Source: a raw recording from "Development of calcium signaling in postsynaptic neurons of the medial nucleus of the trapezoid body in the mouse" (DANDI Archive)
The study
The authors image calcium in neurons of the medial nucleus of the trapezoid body (MNTB), an auditory brainstem relay, in slices from mice aged one day to three weeks, spanning hearing onset at about day 12. Transmitter receptor agonists or trains of electrical stimuli are given.

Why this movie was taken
It is one of many recordings made to compare receptor-driven calcium signals across ages. Here AMPA, an agonist of AMPA-type glutamate receptors, was applied to a slice from a female mouse at postnatal day 8. Widefield GCaMP fluorescence brightens as calcium rises. Left: fluorescence at one fixed contrast, not corrected for bleaching. Right: change from the first 40 s, roughly corrected for bleaching (black -16.4%, dark grey none, white +49.1%). The 100 frames, every second raw frame, are about 6 s apart and cover 0 to 595.1 s. Drug times and doses and the scale are not recorded. Pixels are binned 4x4; motion is not corrected. On the right, paired light and dark edges suggest movement, slowly darkening cells may be bleaching, and bands or uniform shifts may be optical. The view may be rotated or mirrored.

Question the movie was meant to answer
Does calcium in MNTB neurons change when AMPA is applied at this age, and if so when and in which cells?

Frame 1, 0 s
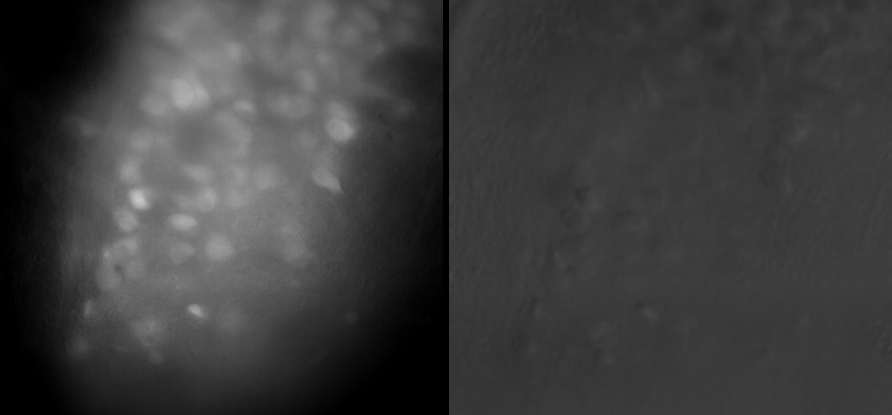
The slice holds a cluster of MNTB principal neurons, whose rounded cell bodies glow with GCaMP above a haze from deeper cells and neuropil. Each principal neuron is normally driven by a giant glutamatergic terminal, the calyx of Held, and sends glycinergic inhibition to other auditory brainstem nuclei. At postnatal day 8 the mouse cannot yet hear airborne sound; in vivo, activity at this age comes from spontaneous bursts generated in the cochlea, an input the slice has lost.

Bath AMPA bypasses the calyx and opens the neurons' own AMPA receptors. Calcium could then enter through receptors lacking GluA2, which are known to be common in young MNTB, and through voltage-gated channels opened by depolarisation. Pumps, exchangers and organelles would work to clear it.

For now the neurons appear to be at resting calcium: the change map is almost uniformly at its no-change level, and the faint paired edges around a few somata suggest slight tissue movement rather than calcium shifts. Some somata are much brighter than their neighbours, but one frame cannot separate higher resting calcium from stronger GCaMP expression or better focus. A few could also be stressed cells near the cut surface. Nothing here yet indicates a drug response.

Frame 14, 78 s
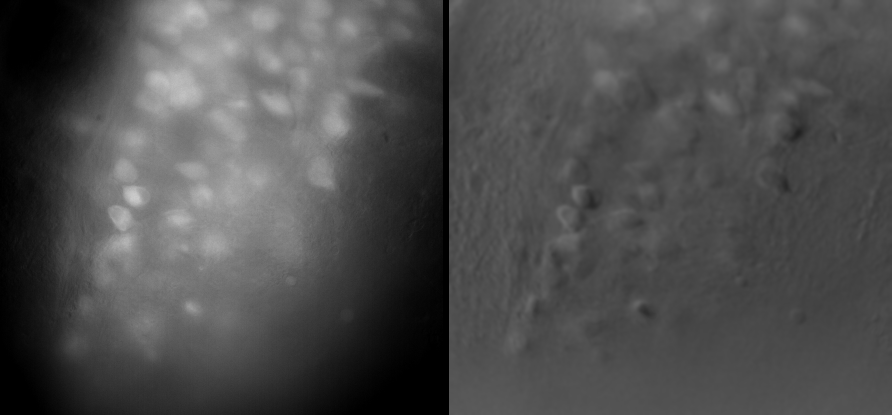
The neurons show no clear shared calcium rise yet; what dominates is the slice drifting and shifting in focus. The somata creep from the first frames onward at a nearly constant pace, so the first 40 s look quiet in the change map mainly because that stretch is its own reference. Light and dark edges now flank the brightest cells, and one soma along the nucleus margin has sharpened into a bright rim around a dimmer centre, probably cytoplasmic GCaMP surrounding a nucleus brought into focus.

A few somata in the denser part of the cluster brighten more evenly across the cell body, growing between 54 and 78 s. These could be early calcium responders, but cells moving into the focal plane would look similar. The surrounding, nearly cell-free tissue also lightens as the glow is carried over it, so that part of the change is probably optical.

A perfusion change could have moved the slice, as could tissue swelling, but neither can be tied to AMPA here. A real AMPA response should brighten whole cells abruptly, well beyond these gradual changes.

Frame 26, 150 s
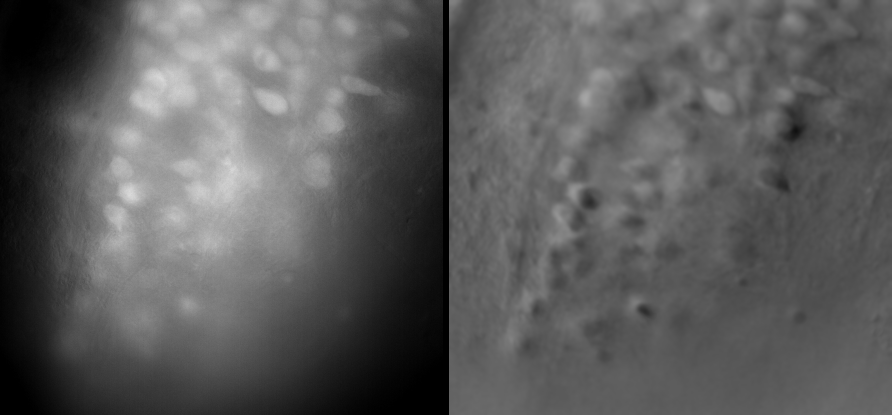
The first sign of a calcium response appears near the end of this interval, in the middle of the nucleus. From about 126 s a compact, blurred glow there begins to brighten faster than its surroundings, and between 144 and 150 s it steps up sharply. Over those 6 s it gains about 2.6%, while most of the dense part of the cluster and the cell-poor margin gain less than 1%. A second blurred spot just inside the sparse side steps up at the same time. Both are about the size of a cell or two and out of focus, so they are probably principal neurons outside the focal plane starting to load with calcium. The slow growth before 144 s could still be partly focus; the step at 150 s is harder to explain that way.

The sharply focused somata tell a different story. A tapered soma in the denser part brightens but also gains a crisp outline, a neighbour resolves into a rim around a dim centre, the bright pair at the nucleus margin blurs, and some somata toward the sparser end fade. Such opposite changes, while the slice keeps creeping, suggest tissue tilting or swelling through the focal plane rather than calcium. Further spread of the glow to other cells would favour a receptor-driven rise.

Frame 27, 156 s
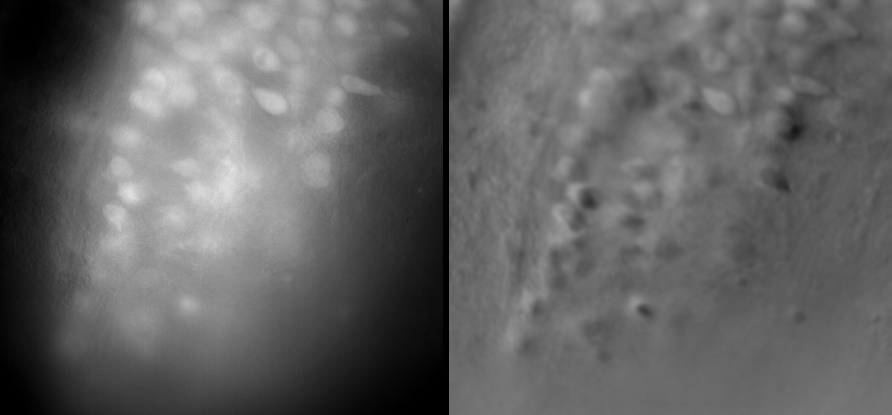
Calcium now rises together in several cells, most likely because AMPA has reached the nucleus. Over these 6 s, compact, cell-sized spots brighten in the middle of the nucleus, just inside the sparse side and at the sparser end, each by about 4 to 5%, while the dense part gains about 1% and the cell-poor tissue on either side about 2%. Two more spots brighten at the dense end. The light and dark edges around the marginal neurons keep almost the same pattern, so new movement does not explain these steps.

The spots are blurred, so the responders are probably principal neurons lying out of focus, likely deeper in the slice; their scattered light would also account for much of the smaller gain in cell-poor tissue. A lamp or bath change would not single out individual cells. Most sharply focused somata do not brighten beyond the haze around them.

AMPA receptors before hearing onset in this nucleus are known to be rich in GluA1 with almost no GluA2, and so calcium-permeable (PMC6961283). Entry through them, plus voltage-gated channels opened by depolarisation, could both feed this rise; the movie does not separate the routes.

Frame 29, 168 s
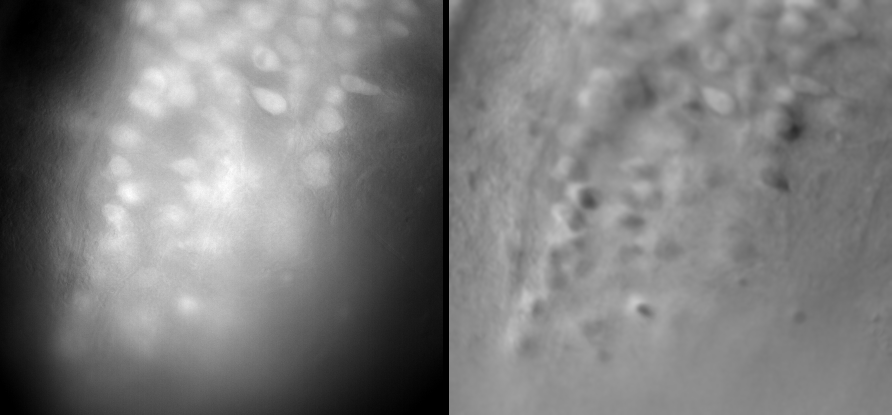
The calcium response spreads and is steepest now, with the largest 6 s gain between 156 and 162 s and a slightly smaller one to 168 s. It moves toward the sparser end, which gains about 11% over these 12 s in a broad dome centred on a blurred small soma, against about 6% in the middle and 5% in the dense part. Edge pairs hold their shape, so movement is not the cause.

The order is informative: the middle of the nucleus started first, the sparser end follows within about a step, and the dense end lags by several seconds. The spots lit at 156 s now stand out less because tissue around them is catching up. AMPA reaching deep cells at different times could produce this sequence, as could cells differing in receptor number.

A lamp change should scale all tissue alike, and this gain is neither uniform nor proportional to brightness. The smooth dome fits many neurons and their dendrites loading below the focal plane, with their scattered light also lifting the cell-poor flanks. Most sharply focused somata still rise only in step with the haze, so a response of their own cannot be shown.

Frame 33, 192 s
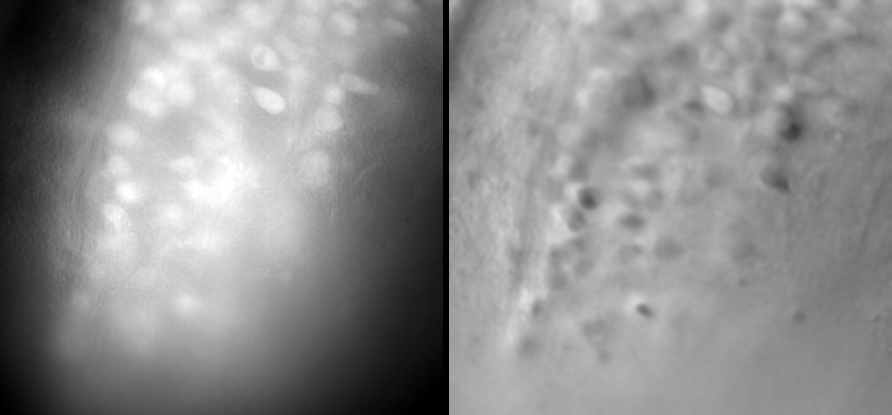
The calcium response reaches its plateau. Fluorescence in the middle of the nucleus climbs without interruption through 192 s, but each 6 s step is smaller than the last, and by 192 s the rise is about 15% above its level just before the response. The dense part and the cell-poor margin gain proportionally more than the middle during this stretch, so the late phase looks like slower cells, and their scattered light, catching up. A dip at 174 s is confined to the two ends of the field and is an imaging band, not a pause in the cells.

The whole rise took roughly 40 s, too slow for a single synaptic event and suited to a bath-applied agonist penetrating the slice. The flattening would follow if calcium entry falls as receptors desensitise, which AMPA is known to cause strongly, while pumps and exchangers catch up; drug dilution would do the same.

The tapered soma and its neighbours brighten roughly in step with the haze rather than beyond it, and some blurred somata are becoming harder to pick out. These focused cells may be at the cut surface and less responsive, or slow defocus may be offsetting a small rise of their own.

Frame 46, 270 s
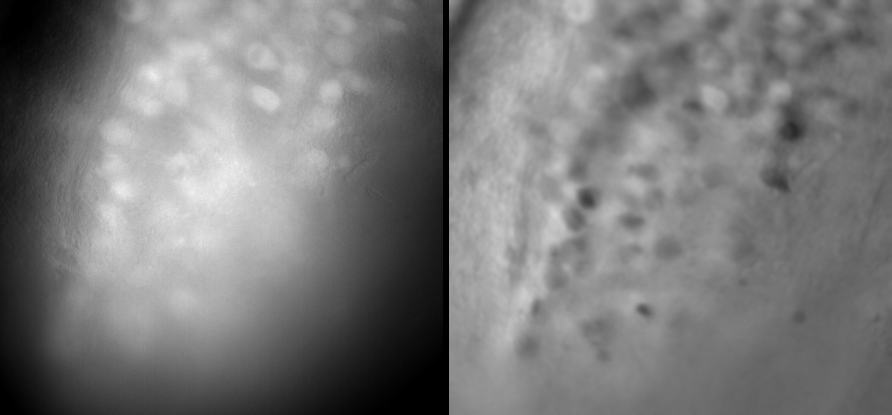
The calcium response peaks at about 192 to 198 s and then begins a slow recovery. By 270 s the middle of the nucleus has lost roughly a quarter of its rise. The sites that responded most fall most, with the sparser end losing about 8% and the middle about 5%, while the cell-poor tissue beyond the sparse side loses about 3% and the opposite flank stays level. That pattern fits neurons extruding calcium after entry has slowed, through receptor desensitisation or drug washout, although bleaching beyond the rough correction adds to it. Abrupt drops and recoveries, as near 198 and 252 s, affect only the ends of the field and are imaging bands.

A decline over minutes, after a rise of about 40 s, suggests that AMPA leaves slowly or that the cells clear a sustained load. The movie cannot say which.

The slice is still moving through focus: the tapered soma becomes rounder and softer, an elongated neighbour fades, and a nearby round soma becomes more distinct. Darkening spots and the band inside the nucleus margin therefore mix recovery, bleaching and defocus, and individual in-focus neurons cannot be followed cleanly.

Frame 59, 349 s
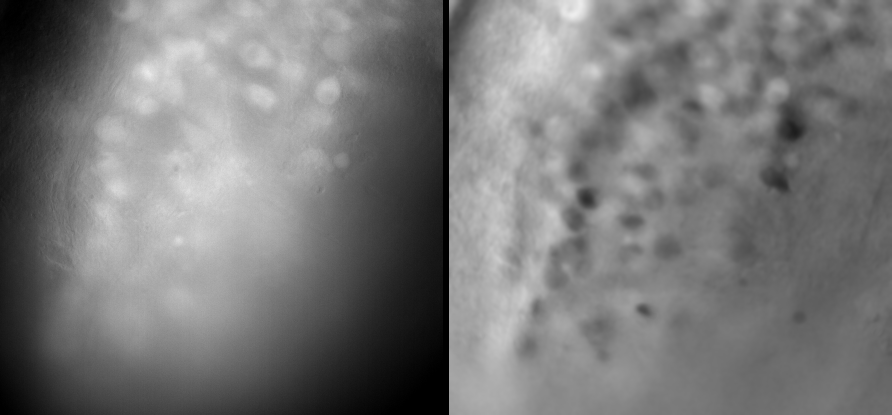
The calcium response keeps fading smoothly over these 79 s, with no new onset. Fluorescence in the middle of the nucleus falls a few percent more, so that by 349 s only a little over half of the peak rise remains. The glow at the sites that responded earliest also sinks back toward their surroundings. Continuing clearance of calcium fits this, but bleaching must contribute, and the two cannot be separated without a calcium-insensitive reference.

The neuron-rich band inside the margin and the tissue beyond the sparse side darken further in the change map, while the cell-poor margin lightens. Part of that contrast comes from tissue creep, which carries the nucleus's glow outward over dim tissue.

Focal drift continues: one soma along the sparse side becomes rounder and clearer, the elongated soma nearby softens, and a compact body deep in the cluster sharpens from about 313 s. These isolated gains come one at a time during a general decline, so they are more likely focus than renewed AMPA action. The darkest spots keep their baseline positions and probably mark places that bright cells have left or where they have defocused, rather than lowered calcium.

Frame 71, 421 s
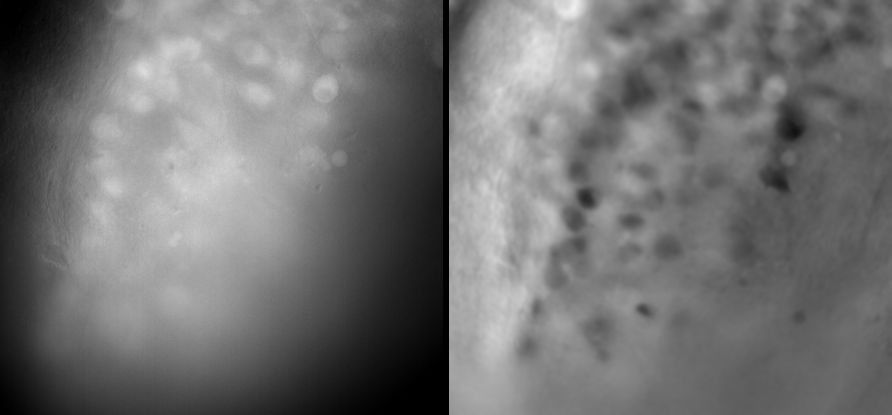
The neurons continue their slow recovery, with no new calcium rise; the middle of the nucleus dims by only about 1% more over these 72 s. The slice keeps creeping at its earlier pace. Somata along the cell-poor margin shift outward, and those on the sparse side drift the same way by slightly less. This carries the nucleus's glow over dim marginal tissue and away from the opposite flank, so displacement explains part of the lightening on one side and darkening on the other, on top of bleaching and falling calcium.

Along the sparse side, one soma becomes rounder with a crisp rim, a small neighbour gains a clear outline, and another spreads into a pale disc. Excitatory agonists can make neurons swell as sodium and water enter, but the rimmed soma and its small neighbour keep essentially the same radius from 349 to 421 s while their edges stay crisp, so movement through focus is the better reading. The compact body deep in the cluster softens and elongates from about 397 s, so its earlier sharpening was probably focal rather than a calcium signal.

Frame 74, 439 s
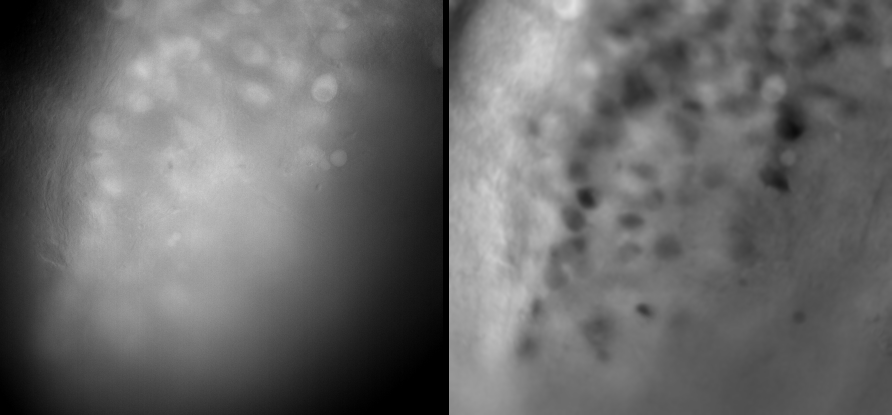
The neurons show no new calcium response over these 18 s. Fluorescence drops at 427 s, returns by 433 s and drops again by 439 s, but these steps of 3 to 5% are concentrated at the two ends of the field, while the middle of the nucleus changes by less than 1%. Cells cannot switch calcium in bands that cut across the tissue, so this flicker is an imaging effect. Read from the steady middle, the response is still subsiding slowly.

The rimmed soma on the sparse side keeps its size and dim centre, while its small round neighbour looks slightly softer. Neither visibly enlarges, so this interval adds nothing to the swelling idea, although 18 s is too short to exclude slow water entry. The live somata keep creeping outward at their usual pace; the dark patches stay put because they mark baseline positions. The step is small enough that it should not hide a sizeable rise shared among the neurons, so none of them is being re-excited. Falling drug level, desensitised receptors or continuing calcium clearance would all leave the cells quietly recovering like this.

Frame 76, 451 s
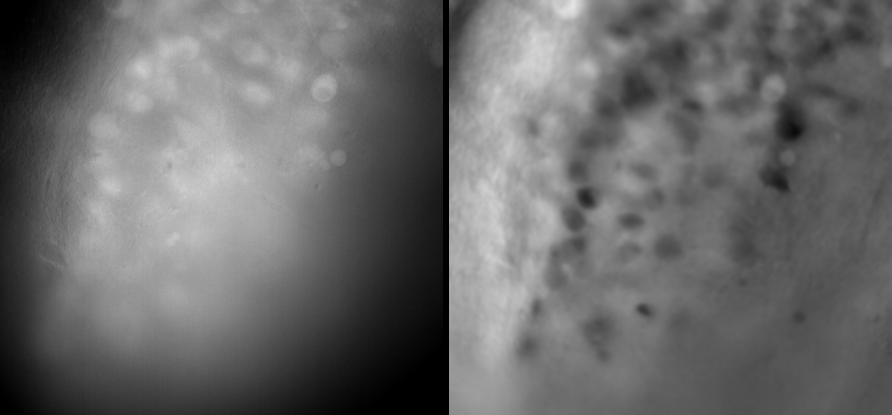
The neurons do not visibly change over these 12 s. Somata along the margin and on the sparse side keep their brightness relative to the surrounding haze, the rimmed soma and its small round neighbour keep their outlines, and overall fluorescence in the middle of the nucleus is steady to within about half a percent.

The slice moves only slightly in so short a time, so movement is unlikely to be hiding a large calcium rise shared among the in-focus neurons. Some of the earlier broad response still lifts fluorescence above its level before the rise, so the quiet probably reflects cells late in recovery: entry through desensitised or vacated AMPA receptors is small, and pumps and exchangers keep pace with it. However, GCaMP that was already strongly calcium-bound, or neurons in poor health, would also give a flat signal in the focused cells. This quiet stretch shows only that no second wave of activity follows; it cannot show whether AMPA is still in the bath.

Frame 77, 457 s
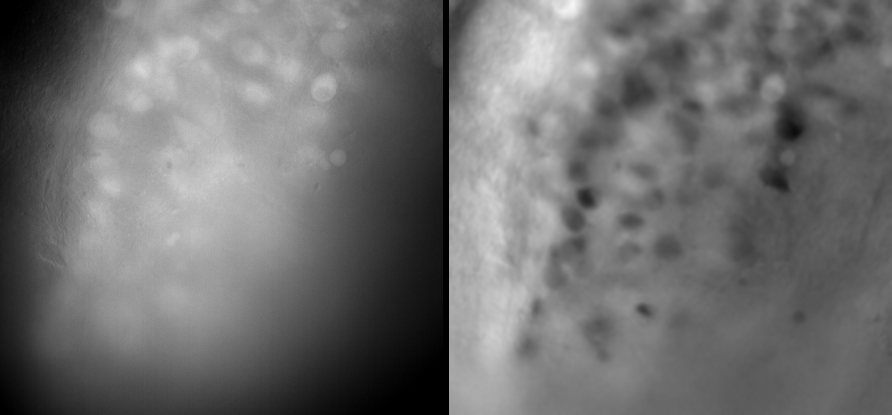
The neurons show no new calcium rise over these 6 s. The rimmed soma, its small round neighbour and the somata along the margin keep their shape and nearly their position.

What shifts is the background at the two ends of the field, which lightens by nearly 3%, while the middle of the nucleus, the middle of the cell-poor margin and the tissue beyond the sparse side stay within about 0.2%. The change runs in soft bands that ignore cell outlines, so it is the same imaging flicker as at 427 to 439 s rather than calcium moving in neurons or their processes. AMPA reaching one side first could in principle produce a gradient, but it would not brighten both ends at once and leave the centre untouched. The neurons there therefore still appear to be in quiet recovery, with no evidence of renewed receptor activation.

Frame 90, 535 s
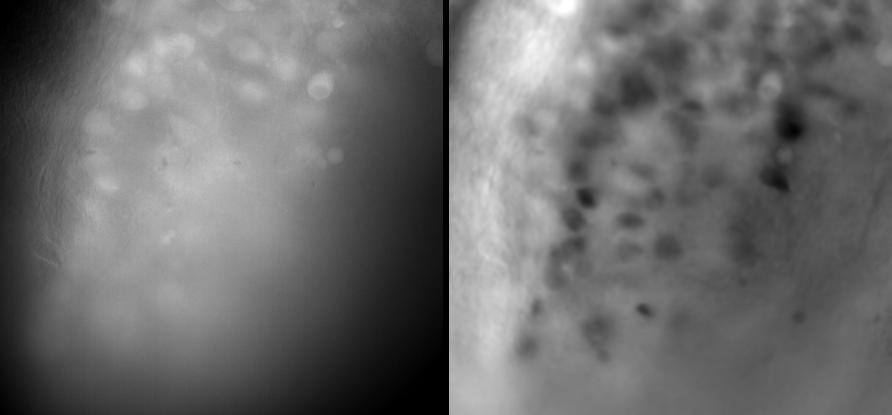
The neurons show no new calcium rise over these 78 s and keep dimming gradually. Somata and haze fade together, with the middle of the nucleus losing under 2%. This is probably the tail of the calcium recovery mixed with bleaching, and the two cannot be told apart here.

The slice continues its steady creep. Marginal somata and the small round neighbour of the rimmed soma move outward by similar amounts, while the rimmed soma moves less and cells inside the dense part least. This unequal displacement means the nucleus is stretching slightly or tilting, as slow swelling or relaxation of the slice could do. The rimmed soma's edge becomes softer and slightly broader, which fits a focus change better than water entry, because a cell that swelled in focus would keep a crisp border.

The dark patches barely move while the live somata shift, supporting the view that many are footprints of bright cells' baseline positions. No abrupt step marks AMPA washing out or a second exposure, so the neurons appear to be settling rather than responding again.

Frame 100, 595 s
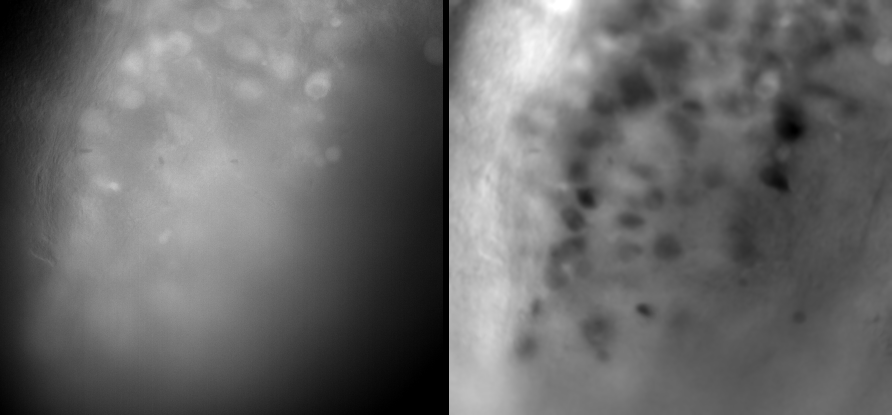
The neurons end the recording late in recovery, with no new shared calcium rise. From 535 to 595 s the middle of the nucleus dims by about 1% more, and the slice keeps creeping: marginal somata move slightly outward, the rimmed soma moves a little less, and it and its small neighbour soften.

One local change stands out. Within the blurred pair at the nucleus margin, a small spot sharpens and brightens gradually from about 553 s, at the end facing into the nucleus. Calcium could be rising in part of one cell or process, but a structure coming into focus is likelier, since the spot is smaller than a soma and neighbouring somata do not brighten with it.

Across the whole recording, the neurons answer once. A rise begins at about 150 s in cell-sized sites in the middle of the nucleus and near its sparse side, spreads toward the sparser end, peaks near 192 s and subsides over minutes. AMPA-driven calcium entry is the best explanation, though the drug's arrival is unmarked and no antagonist was given. The responders lie mostly out of focus, so the sharply focused somata, which only follow the haze, cannot be scored: poor health, desensitisation or defocus could hide their response.

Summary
MNTB principal neurons normally receive glutamate from the calyx of Held. Bath AMPA should bypass that terminal, depolarise many neurons together and raise calcium through voltage-gated channels and through AMPA receptors, which almost lack GluA2 before hearing onset and so pass calcium (PMC6961283). The neurons began in apparent rest, while the slice crept through focus from the first frames, so some somata sharpened and others blurred or left their baseline positions as dark footprints. A compact glow in the middle of the nucleus grew from about 126 s. At 150 to 156 s it and other cell-sized sites stepped up together. The rise spread toward the sparser end, was steepest at 156 to 162 s, lagged in the dense end, and peaked near 192 s about 15% above its level just before. It then subsided: a quarter was gone by 270 s and nearly half by 349 s, with bleaching adding to the later fall. No second response followed to 595 s. Brief jumps at the two ends of the field, as at 174 and 427 s, are imaging bands.

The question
Yes, calcium very probably rises. The response starts at about 150 s, first visible in the middle of the nucleus and just inside its sparse side, then at the sparser end by 156 s, and is field-wide by 192 s. The first sites are cell-sized and gain 4 to 5% in 6 s while the dense part gains 1%, so a lamp or bath change does not explain them. Rises beginning within about 25 s of the same moment appear in other slices of the study given AMPA or NMDA; in one P8 AMPA slice, most somata clearly brighten above the haze at that time. Which cells respond is less certain. Most responders here are out of focus, probably deep principal neurons with their dendrites, and their scattered light lifts cell-poor tissue too. Most sharply focused somata rise only in step with the haze, so they cannot be called responders or non-responders. The drug time is unmarked and there is no antagonist or vehicle test, so AMPA as the cause is inferred from timing and pattern.

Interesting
1. The response starts in the middle of the nucleus and reaches half its height there several seconds before the dense end. AMPA may reach some cells first, or cells may differ in receptor number. The order is visible; the cause is a guess. Local puffs of AMPA onto single cells, or a dye logging drug arrival, would separate these.

2. Out-of-focus cells respond while most focused somata do not exceed the haze. Focused cells may be surface neurons damaged by slicing, or defocus may offset a small rise. Confidence in the difference is moderate. Two-photon imaging through the depth with a calcium-insensitive reference, a viability dye and a depolarising potassium challenge would test this; cyclothiazide would show whether desensitisation limits the signal.

3. The slice deforms as it creeps: somata along the margin and on the sparse side travel about one cell diameter, farther than cells in the dense interior. Because the creep began before the calcium rise and did not speed up with it, AMPA-driven swelling is unlikely to be its main cause, and the rimmed soma on the sparse side did not enlarge while in focus. Relaxation or perfusion could move the tissue. Timed z-stacks with vehicle, AMPA, and AMPA plus an antagonist would test this.

